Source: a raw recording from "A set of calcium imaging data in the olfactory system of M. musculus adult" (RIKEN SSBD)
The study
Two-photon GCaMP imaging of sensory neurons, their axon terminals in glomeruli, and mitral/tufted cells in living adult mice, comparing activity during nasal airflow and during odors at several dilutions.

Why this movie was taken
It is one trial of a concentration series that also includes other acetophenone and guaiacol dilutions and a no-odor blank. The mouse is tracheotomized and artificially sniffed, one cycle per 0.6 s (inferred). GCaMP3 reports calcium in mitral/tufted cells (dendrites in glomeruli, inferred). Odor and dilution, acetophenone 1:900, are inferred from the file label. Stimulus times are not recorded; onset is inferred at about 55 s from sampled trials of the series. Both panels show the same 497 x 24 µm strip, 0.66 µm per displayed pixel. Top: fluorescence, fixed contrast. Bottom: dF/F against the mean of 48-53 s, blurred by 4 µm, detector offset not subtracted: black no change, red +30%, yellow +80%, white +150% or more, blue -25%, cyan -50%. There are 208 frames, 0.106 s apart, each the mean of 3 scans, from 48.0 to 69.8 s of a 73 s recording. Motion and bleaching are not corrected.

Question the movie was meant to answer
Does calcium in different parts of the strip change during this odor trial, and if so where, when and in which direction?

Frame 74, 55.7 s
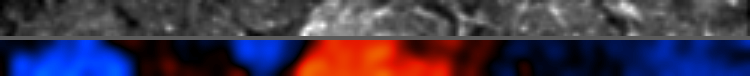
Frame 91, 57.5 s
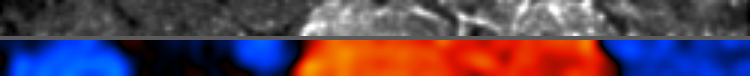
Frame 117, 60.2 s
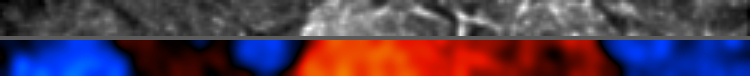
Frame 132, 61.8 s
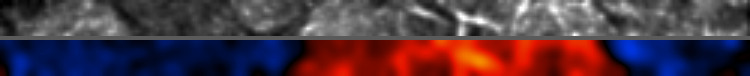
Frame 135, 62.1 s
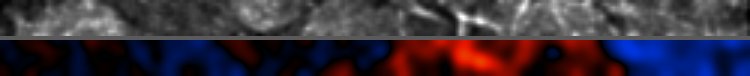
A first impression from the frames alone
Odor separates the sniff phases of two glomeruli that peaked together on airflow alone. Before the odor both territories rise together in each sniff. During it, central calcium is high at about 58.8, 60.6 and 61.2 s, while the second territory is high at about 58.0, 59.8, 60.4 and 61.0 s. Folded on 0.6 s, the second leads by roughly 0.2 s or follows by 0.4 s, so 'opposite' may be too strong: a fast rise and slow decay could place the central trough under the neighbour's peak. A phase change specific to odor could carry odor identity or strength (inference). Different receptor latencies, lateral inhibition between the two, or odor-driven and airflow-driven input arriving at different sniff phases could produce it.

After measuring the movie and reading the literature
Acetophenone splits sniff timing of two bulb territories
Two neighbouring patches of one mouse's olfactory bulb brighten together on each sniff of plain air, but in both acetophenone trials they brightened nearly half a sniff apart, while in two guaiacol trials and one no-odor trial they stayed almost together.

Not tested, first: there is no airflow trace, varied sniff rate, repeat trial, second mouse or manipulation of inhibition. Cause and any coding role are therefore open.

On clean, artificially sniffed air, the central territory and the one beyond the branch crossing brighten together, 6 ms apart in a 0.598 s sniff. In acetophenone 1:900 both become brighter, but their rhythms part: the second peaks 241 ms before, or equally 357 ms after, the centre. Four of four non-overlapping windows give -277 to -233 ms. The first reader's observation holds, including the caution that 'opposite' is too strong: the angle is 145 degrees.

Both move. The centre advances about 95 ms and the second territory shifts about 268 ms later, while depressed regions at either end move at most 24 ms. The shift builds over about two seconds. Indicator kinetics and saturation moved simulated peaks at most 44 ms. Averaging three scans, sampling and display gamma leave relative timing intact; motion and saturation are negligible. The processing could not have produced it.

The split occurs in two of two acetophenone trials (-241, -244 ms) and none of three others: blank -9, guaiacol 1:900 -46, guaiacol 1:8100 -27 ms. For this pair it goes with acetophenone and is alike at two doses. Dependence on strength is not seen, but two doses of one odor do not show general invariance.

Several measurements limit this. Guaiacol 1:900 also shifts timing elsewhere, by 53-62 ms in two left territories. At 1:8100 the second territory hardly responds, so absence there is a weak comparison. After acetophenone 1:100 the pair stays split by 265 ms for seconds, now because the centre stays 220-252 ms early while the second has returned. So the split is not confined to the odor period.

A late second territory is favoured: its first peak comes almost a second after the centre's, and its phase slides later step by step. Odorant-dependent late input is my first choice. Its trough follows the centre's peak by 55-60 ms, as inhibition would also give, but its return to baseline phase while the centre is still active counts against that.

The finding is probably not new. Its likely source, 'Mechanosensory-based phase coding of odor identity in the olfactory bulb', is confirmed only as a reference and was not read. The nearest paper opened, PMC8059884, reports odorant-specific glomerular timing over a smaller range. What remains here is a controlled confirmation in one pair.

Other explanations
1. Waveform shape or indicator kinetics (the first reader's refuter): about 3%. Waves are near-sinusoidal (skew -0.21 to +0.20); identical simulated spikes with tau 0.1-1 s and saturation shift peaks only -44 to +22 ms. Equal-tau deconvolution leaves -237 ms but is a weak test. This does mean the small guaiacol offsets (-27 and -46 ms) could be kinetic.
2. Aliasing or 3-scan averaging: under 1%. 5.68 frames per sniff, zero lag in the same sampling before odor and in blank, lags recovered in simulation.
3. Motion, saturation, gamma: about 1%.
4. Sniff clock reset: under 1%; two ROIs in the same frames, L and R keep phase.
5. Light leaking from C into S: under 2%; it would pull S toward C.
6. Inhibition recruited with C: S trough follows C peak by about 55-60 ms in 2 of 2 acetophenone trials; S correlates negatively with C (R2 0.53, 0.63). Against: L and G3 are depressed but keep phase within about 45 ms in most windows; and after Acp 1:100, C stays active until about 67 s with S back on its baseline phase (+9 to +38 ms), so C's activity alone does not force S into antiphase.
7. Weak drive makes S late: guaiacol 1:8100 shows no lag (-27 ms), but S was only 1.15 of baseline there versus 1.41-1.52 in acetophenone, so this is not an equal-strength test. It is not excluded that intermediate drive is needed.

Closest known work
Nearest opened: PMC8059884 (passages). Same: glomerulus- and odorant-specific timing of inhalation-linked drive to M/T dendrites, near-sinusoidal averages. Differs: glutamate, latencies over a 127 ms range; in the passages read, no pair that is in phase on clean airflow and nearly antiphase in odor. What is left as new against it: only this large split of one pair, repeated at two dilutions, which is likely covered by the unread source.
Iwata et al. 2017 (no PMC id found, not opened): very likely the same data and claim.
PMC7378796 (opened, passages): sniff-locked M/T and OSN calcium, cites Iwata; no odor split of two glomeruli in the passages read.
PMC12236928 (opened, passages): glomerular latency ranks swap between two odors, and M/T cells of late glomeruli are mostly inhibited early; odor-dependent order as here, but latency rather than phase.
PMC6597857 (opened, one passage): artificial inhalation; late M/T responses and possible feedforward inhibition.
PMC6325545 (opened, passages): phase versus time models across sniff rates; no airflow-odor pair.

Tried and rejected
Fixed 0.6 s fold: gave slow spurious drift, since the period is nearer 0.598 s; replaced. Pure inversion of C explains only 53-63% of S variance. Equal-tau deconvolution kept only as a weak test. x 455-500 excluded because it mixes both rhythms. 'Guaiacol causes no phase shift' rejected: in guaiacol 1:900, L moves -53, G3 -62 and S -41 ms. 'Split ends with odor' rejected for Acp 1:100: S-C is +265 ms afterwards, now because C is 220-252 ms early while S is back at baseline. 'Constant across odor' rejected: it builds over about 2 s. General concentration invariance rejected as a claim. Ten searches used; the last refused.

